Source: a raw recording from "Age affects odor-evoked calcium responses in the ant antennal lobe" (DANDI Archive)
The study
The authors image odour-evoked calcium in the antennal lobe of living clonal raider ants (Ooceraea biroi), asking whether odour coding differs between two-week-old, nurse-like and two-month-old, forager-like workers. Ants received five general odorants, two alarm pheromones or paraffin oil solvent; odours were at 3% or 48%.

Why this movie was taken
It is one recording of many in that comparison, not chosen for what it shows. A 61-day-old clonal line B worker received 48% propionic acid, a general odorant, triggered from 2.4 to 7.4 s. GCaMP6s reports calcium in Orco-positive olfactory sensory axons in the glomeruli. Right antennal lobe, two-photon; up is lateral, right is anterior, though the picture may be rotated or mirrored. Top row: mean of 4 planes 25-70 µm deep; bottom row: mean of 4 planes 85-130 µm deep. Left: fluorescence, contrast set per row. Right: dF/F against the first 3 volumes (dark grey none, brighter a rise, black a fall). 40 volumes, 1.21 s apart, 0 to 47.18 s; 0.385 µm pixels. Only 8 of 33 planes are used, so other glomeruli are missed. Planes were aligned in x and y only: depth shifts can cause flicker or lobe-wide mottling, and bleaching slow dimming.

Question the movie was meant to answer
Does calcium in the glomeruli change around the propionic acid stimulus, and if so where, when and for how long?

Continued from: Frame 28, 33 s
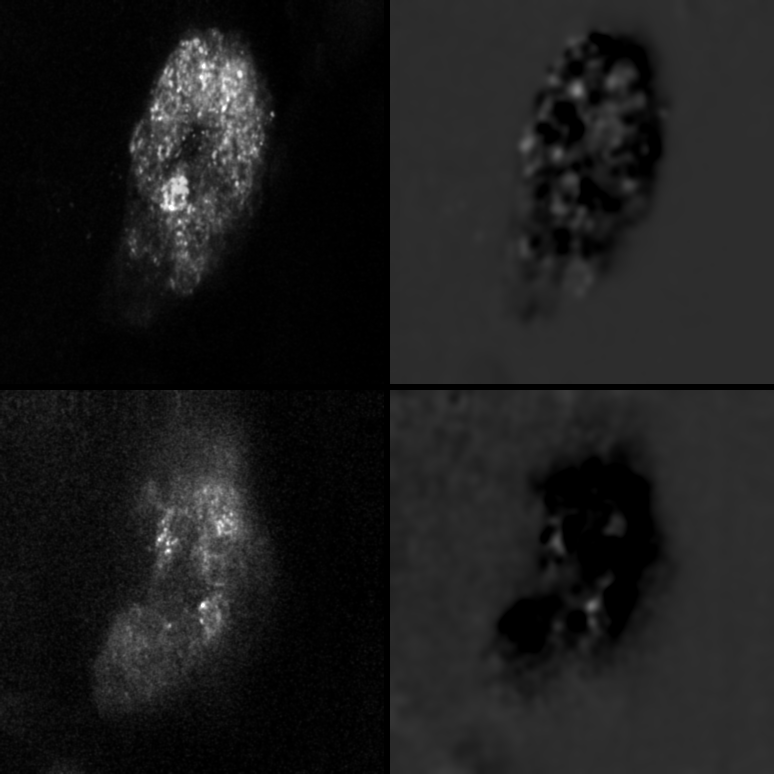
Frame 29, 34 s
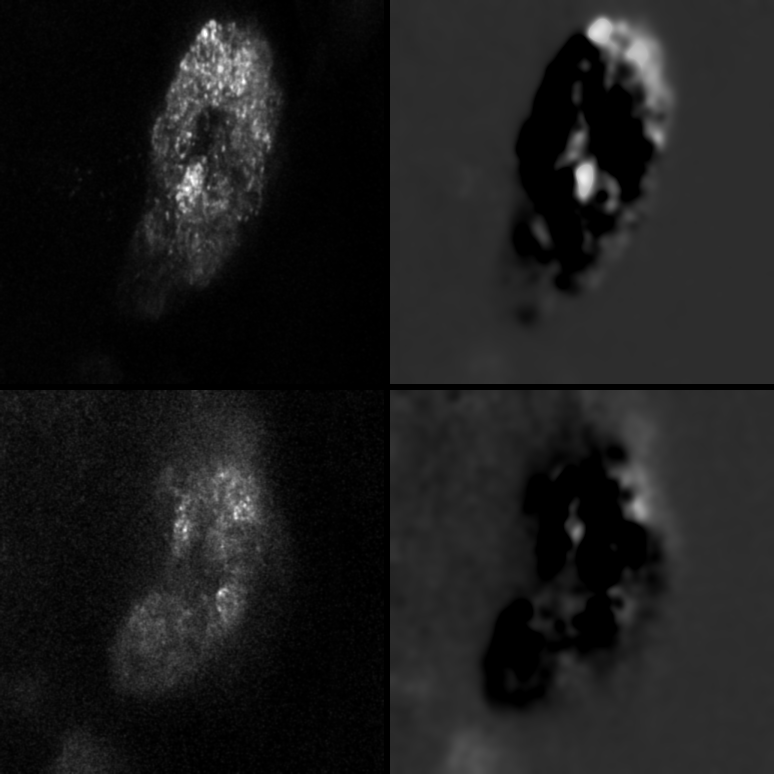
The antennal lobe is now sliding sideways after its jump in depth, about 27 s after propionic acid ended, so the intense GCaMP6s rises and falls still map displacement rather than calcium. The superficial oval, the three deep terminal clusters and the rounded lobule all move a similar distance toward the lobe's broad end and one flank. Axon terminals entering formerly empty space give a rise along that leading rim, while the vacated side turns to a fall.

The strongest central rise lies where the bright glomerulus now sits, over dimmer reference tissue, as at 4 s. This glomerulus also looks longer and more broken up, and the dim core remains open, so the depth has not recovered.

Depth loss followed by a sideways slide repeats the order at 23 to 24 s, favouring a recurrent body movement. This time both depths travel together, so the lobe is moving more as a rigid unit than tilting. Faint tissue beyond the lobule also brightens in the deep planes, probably carried in by the same movement.

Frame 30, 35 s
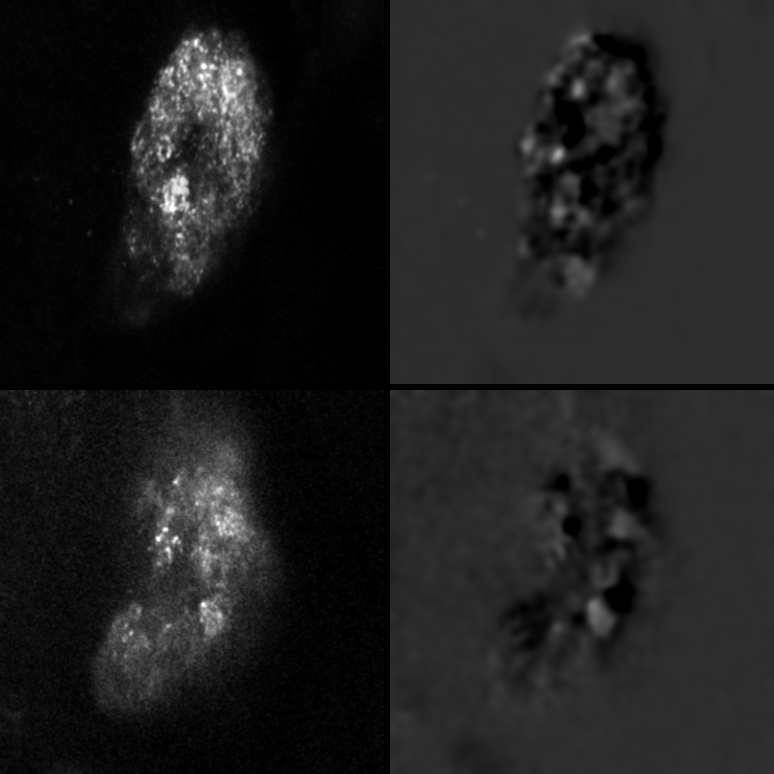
The antennal lobe has swung back within one volume, about 28 s after propionic acid ended, so the sharp GCaMP6s recovery is axon terminals re-entering the planes. Both depths return together. The superficial ring of terminals closes again, the dim core narrows and the bright glomerulus regains its compact, rounded form. Its intense dF/F spot disappears as it moves back, supporting displacement rather than a calcium transient.

The lobe stops at its resting place rather than overshooting: both depths sit within about 0.2 µm of where they lay at 5 s. The small rises on the flank it slid from come from the displaced volume in the baseline, because the terminals there are no brighter than at 0 to 1 s. The fall along the rim that led the slide is part of a general loss of about 15% across the superficial neuropil, so depth is not fully restored. The deep cluster nearest the lobule again pairs a rise with a fall, as at 25 s. The tapered-end glomerulus again looks raised, but it gains only about 10% at most on its pre-odour level. The lobule regains only some granular terminals. This third excursion lasted about as long as the others, strengthening the case for a repeated body movement, such as a muscle contraction.

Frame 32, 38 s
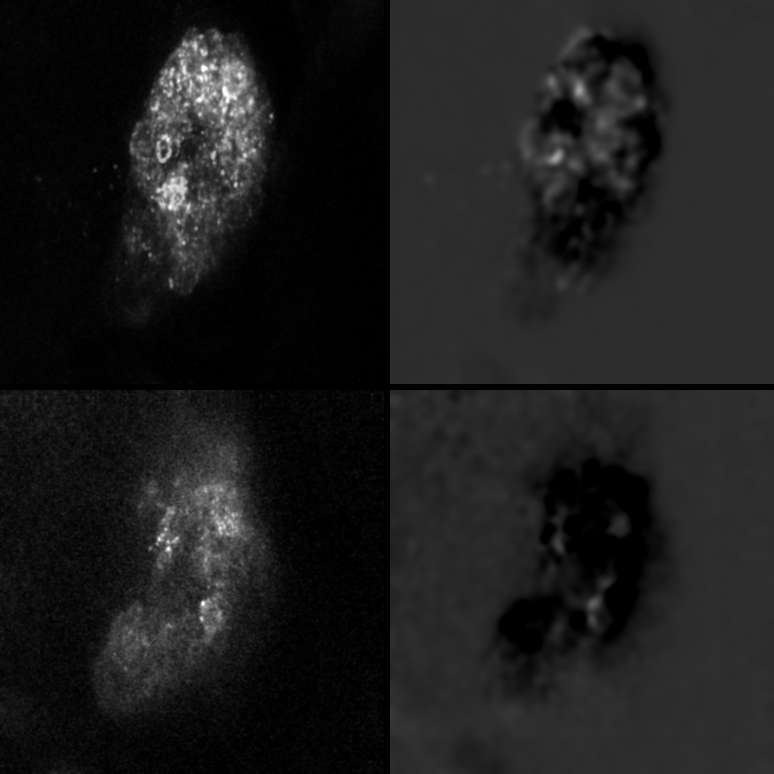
The antennal lobe overshoots in depth and then jumps a fourth time, about 30 s after propionic acid ended, so the deep GCaMP6s swing is displacement rather than a burst of calcium followed by inhibition. At 36 s axon terminals fill the deep neuropil's upper margin and the rounded lobule regains some granules, giving a broad rise. One volume later both are gone and most of the deep neuropil shows a fall, while the deep cluster nearest the lobule changes from a compact patch to a hollow outline, as if cut at another level.

The superficial planes change far less. The small ring of terminals stays sharp, whereas it vanished at 23 s and broke up at 33 s, and signal is lost mainly toward the tapered end. The lobe probably tilted, or moved partway through the scan after the shallow planes were taken. Only about 5 s separates this jump from the third, so the body movements are not evenly paced.

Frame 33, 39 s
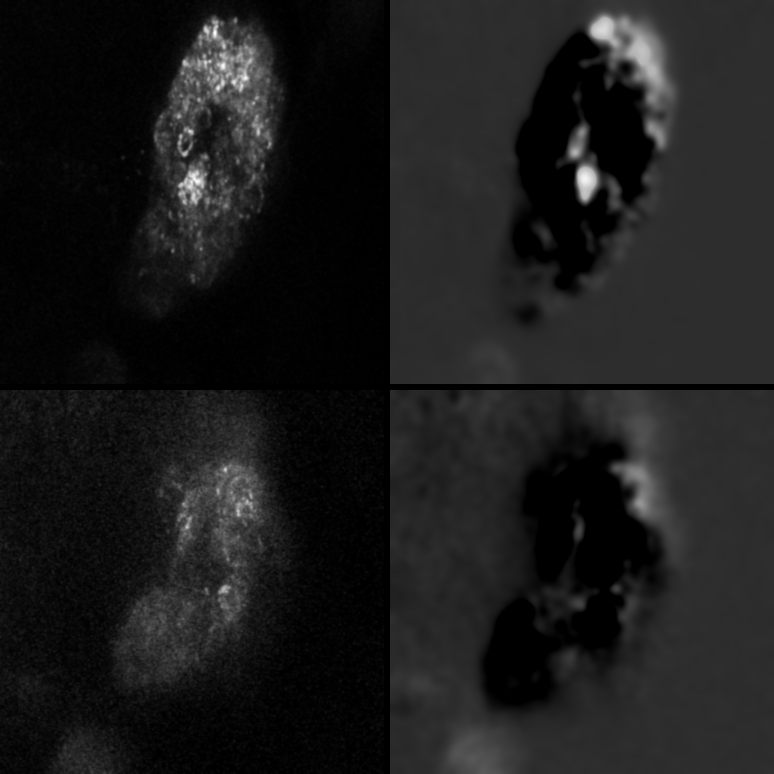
The antennal lobe has gone from its fourth depth jump into a sideways slide, about 32 s after propionic acid ended, so the strong GCaMP6s rises and falls again map displacement. The bright glomerulus, the small ring of terminals, the deep clusters and the rounded lobule all travel about 8 to 9 µm toward the broad end and the same flank as at 34 s. The most intense rise lies on the displaced glomerulus, and the smaller one beside it lies on the displaced ring, both now over dimmer reference tissue.

The superficial terminals, largely spared at 38 s, now dim widely as the core opens. This fits a movement that began partway through the earlier scan, although a tilt remains possible. The ring stays whole during this slide, whereas it was broken during the one at 34 s, so the depth reached probably differs.

Diffuse tissue beyond the lobule appears strongly in the deep planes and faintly in the superficial ones, probably neighbouring brain carried into view. Depth loss followed by a slide has now occurred three times without odour, further supporting a repeated body movement.

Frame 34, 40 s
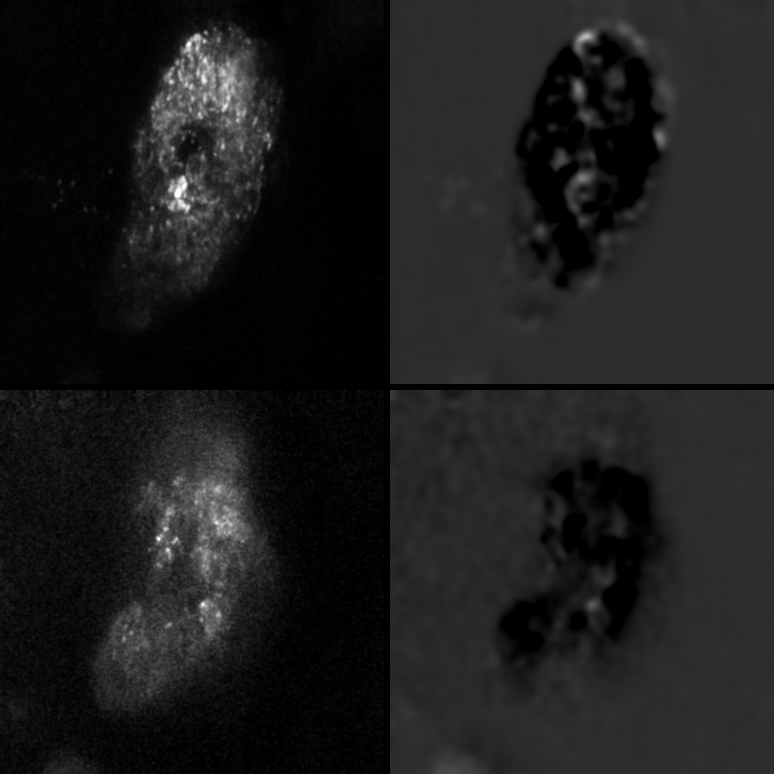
The antennal lobe is swinging back from its fourth excursion, about 33 s after propionic acid ended, but it has not regained its depth, so the remaining GCaMP6s loss is still mostly missing tissue rather than inhibited terminals. The superficial oval, deep clusters and lobule all move back from the flank they had slid toward. The rise along the leading rim shrinks, and the intense spot on the bright glomerulus becomes a thin rim around a darker centre, as expected if this glomerulus is near its reference place but cut at another level.

Axon terminals partly refill the deep neuropil and lobule, so the deep fall contracts. The superficial fall stays widespread, and the small ring, which survived the slide, now disappears beside an open core. The shallow planes therefore recover less than at 25 and 35 s, probably because the lobe is tilted or was still moving during the scan. Specks outside the lobe are probably processes crossed by these planes. No glomerulus shows a separable calcium response.

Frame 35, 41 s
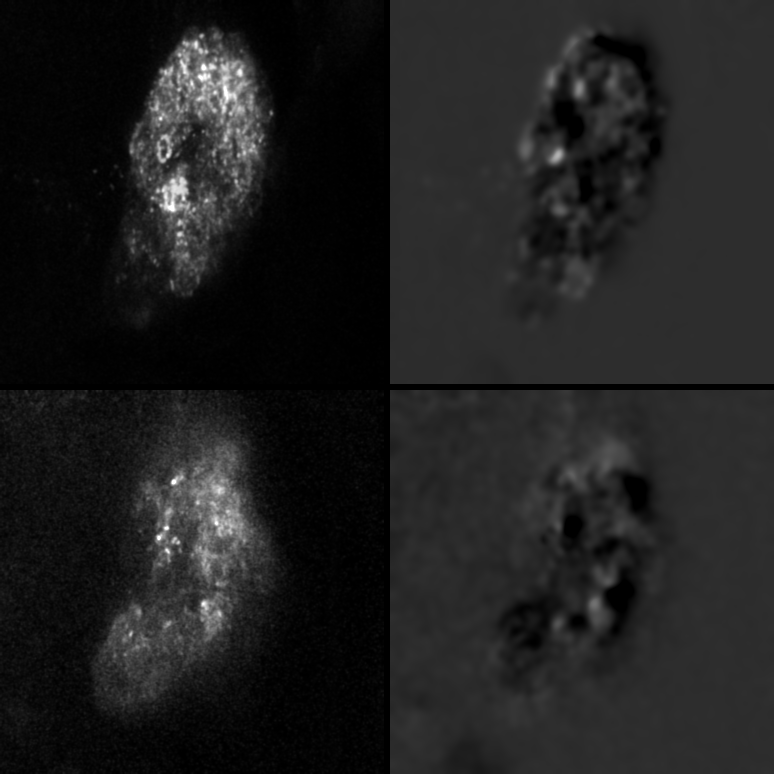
The antennal lobe completes its fourth return about 34 s after propionic acid ended, so the superficial GCaMP6s recovery is axon terminals re-entering the planes, not inhibition lifting. Within one volume, granular terminals refill the oval, the dim core narrows and the small ring reappears. The sharpest rise lies on the ring's lower part, which the 0 to 2 s reference lacked because only an open arch was cut then, so its return through depth explains the rise without a calcium burst.

The superficial tissue moves the last micrometre or so back to its resting place and does not pass it. The rim that led the slide shows a fall because the superficial terminals are still dimmer overall, while the small rises on the opposite flank and at the tapered-end glomerulus come from the displaced volume in the baseline: both are within a few per cent of their level at 0 to 1 s.

The deep clusters barely move sideways, having already swung back by 40 s. Their fall shrinks to patches, but the lobule regains few granules, so its depth remains off. This excursion took about one volume longer to reverse than the others, and the two depths recovered at different times, favouring tilt or movement during the scan.

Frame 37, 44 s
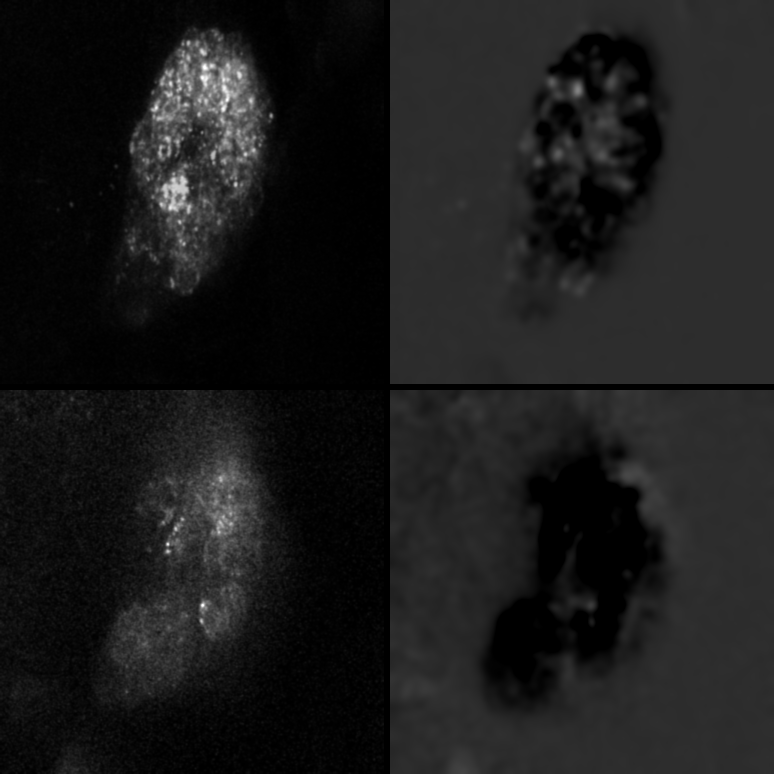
The antennal lobe pauses near its resting position at 42 s, then jumps in depth a fifth time, about 36 s after propionic acid ended, so this near-total deep GCaMP6s fall is again displacement rather than inhibited terminals. During the pause the rounded lobule is still short of granules. One volume later it is smooth, and the inner deep cluster has become a beaded line. The cluster nearest the lobule has opened into a hollow outline like that at 38 s, which favours the same glomerulus being cut at another level, although planes displaced by different amounts are averaged here. In honeybees, sensory axons from one sensillum type branch mainly in the outer region of each glomerulus [PMC4148592], and a similar layout here would probably explain such rims.

Superficially, the bright glomerulus stays in place, while the small ring becomes faint and broken and terminals dim along the margins. The sideways slide has already begun in the deep planes, which are about 4 µm off while the shallow ones have not moved. That fits a movement starting partway through a scan that takes shallow planes first. Jumps now come 5 to 6 s apart, against 10 to 20 s earlier, so the body movement has become more frequent long after the odour.

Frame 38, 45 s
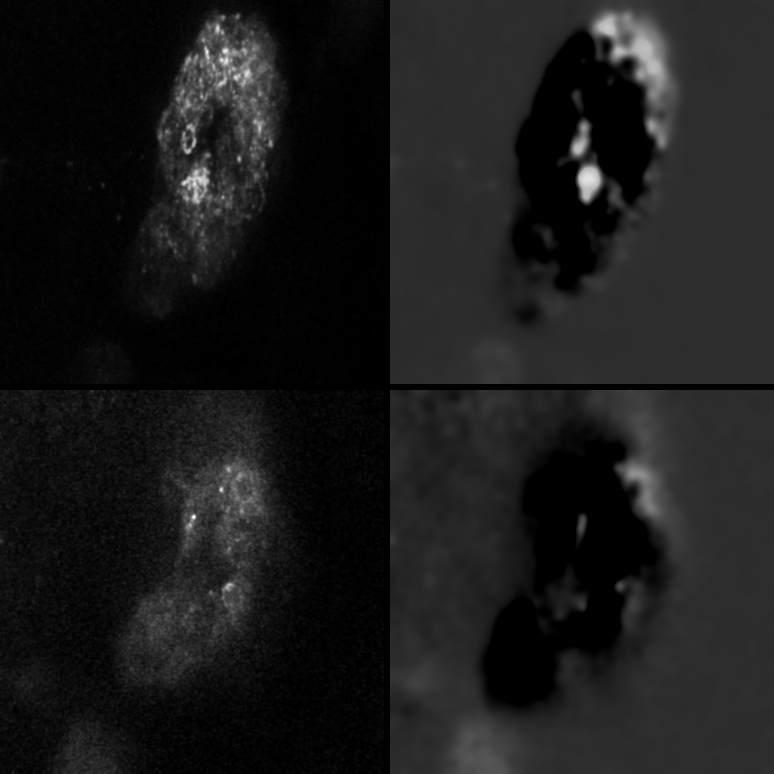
The antennal lobe has moved from its fifth depth jump into the same sideways slide as before, about 37 s after propionic acid ended, so the sharp GCaMP6s rises are displaced tissue, not a late response. The superficial oval, deep clusters and lobule all travel toward the broad end and the same flank. The strongest rises lie on the bright glomerulus and the small ring beside it, now over dimmer reference tissue, while terminals along the leading rim enter formerly empty space.

The ring sharpens as surrounding terminals dim and the core opens, and the tapered-end glomerulus loses its outline, as expected if depth is still changing. Smooth tissue, probably the top of the rounded lobule, now shows faintly in the superficial planes, and the neighbouring tissue beyond it appears at both depths. Deeper structures therefore seem to be rising into view, supporting the idea that the planes cut deeper during each excursion. Jump then slide has now occurred in four excursions without odour.

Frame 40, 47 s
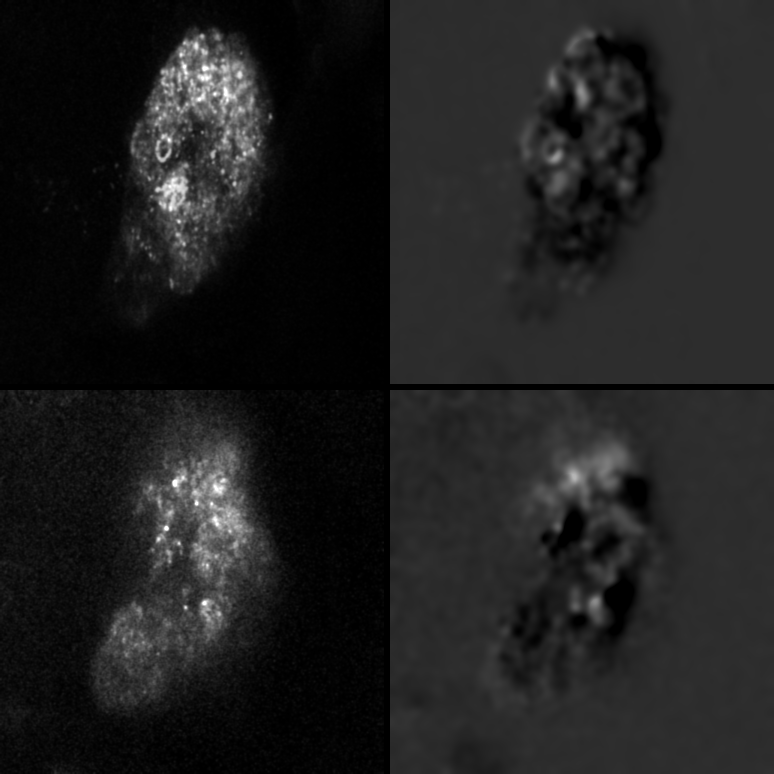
The antennal lobe completes its fifth return about 40 s after propionic acid ended, so the GCaMP6s recovery is again tissue coming back rather than calcium refilling the terminals. At 46 s the deep clusters and lobule have swung back sideways but remain smooth and dim, while the superficial oval is still displaced by about 11 µm. One volume later, both depths have regained terminals, and the neighbouring tissue has left view. This lag, like those at 38 and 40 s, favours movement partway through a scan that images shallow planes first, although a tilt remains possible.

The lobe stops at its resting place sideways, but probably overshoots slightly in depth, because terminals fill the deep upper margin and raise it, as at 36 s. The small spot beside the cluster nearest the lobule, bright at 5 s, is bright again, so it can light up without odour when that level is cut. Even at rest, the terminals are now about 15% dimmer than at the start, probably through bleaching and a remaining depth difference.

The recording therefore establishes no glomerular response to propionic acid. It cannot exclude a weak one, because movement spanned odour onset and contaminated the baseline, and most planes are not shown.

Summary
Orco-positive sensory axons carry odour information from the antenna to the antennal lobe. Neurons sharing a receptor generally converge on one glomerulus, where calcium entry drives transmitter release and GCaMP6s reports it. Here body or brain movement hid most of what that calcium might have done.

At 2 s, as propionic acid was triggered, the lobe probably moved in depth and began to slide sideways. By 4 s its superficial planes were about 9 µm off while its deep planes were already back, and by 5 s both were home. From 6 to 22 s it drifted slowly in depth. Four more excursions began at about 23, 33, 38 and 43 s. Each emptied terminals from the planes, slid the lobe 4 to 11 µm the same way, then reversed within two or three volumes to within a fraction of a micrometre of rest. The same small ring of terminals and bright glomerulus were recognisable after returns, including at 31 and 47 s, so the tissue was displaced rather than remodelled. Muscle contraction or haemolymph movement is the probable cause, but neither is visible.

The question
The movie answers this only partly: it shows no glomerular calcium change that can be attributed to propionic acid, but cannot show that none occurred. Movement at 2 s contaminated the three-volume baseline and overlapped odour onset, and the intense spot at 4 s followed a displaced bright glomerulus. At 5 s, with odour still on and the lobe back, the deep terminals matched their level at 0 to 1 s, except for one spot smaller than a glomerulus, about 30% brighter. It lasted one volume and lit up again at 30 to 31, 36 and 47 s without odour, so depth explains it best. The inner deep cluster that looked raised from 6 s stayed near its 0 to 1 s level; its rise came from the baseline. A second deep site did brighten, by nearly 40%, but only from 11 s, after offset, as neighbouring tissue changed depth; it declined slowly and was near its starting level by 29 s. In another, steadier recording of this ant with the same odour, a deep cluster in a similar place brightened by 30 to 47% from 3.6 to 6 s, though it also fluctuated later. A brief response like that could have been missed here at 2 to 4 s. Weak responses, or responses in planes not shown, remain possible.

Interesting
1. The later four excursions share a depth-then-sideways order and become more frequent, with onsets across all five roughly 21, 10, 5 and 6 s apart. This could reflect a motor rhythm, such as pumping or struggling, perhaps related to arousal. I am fairly sure of the repetition, but unsure of its cause. An odour trigger looks doubtful: the same ant's other propionic acid recording shows no such slide, and its ethanol recording shows lobe-wide dimming at about 29 and 41 s, long after odour. Filming the body during odour and solvent trials, with a calcium-insensitive marker, would test this.

2. A small superficial glomerulus appears as an open arch from the start and as a closed ring from 16 s, and a deep cluster opens into a hollow outline at 38 and 44 s. Sensory terminals may occupy an outer shell, as reported in honeybees [PMC4148592], leaving the core to other neurons. I am moderately sure of the rings, less of the layout. High-resolution stacks co-labelling sensory axons, projection neurons and synapses would test it.

3. One superficial glomerulus is consistently brighter than its neighbours, without an established odour response. It could have denser axons, more indicator or higher basal calcium. The brightness is clear, its cause unknown. Comparing a co-expressed reference fluorophore before and after silencing or removing the antenna would separate these.

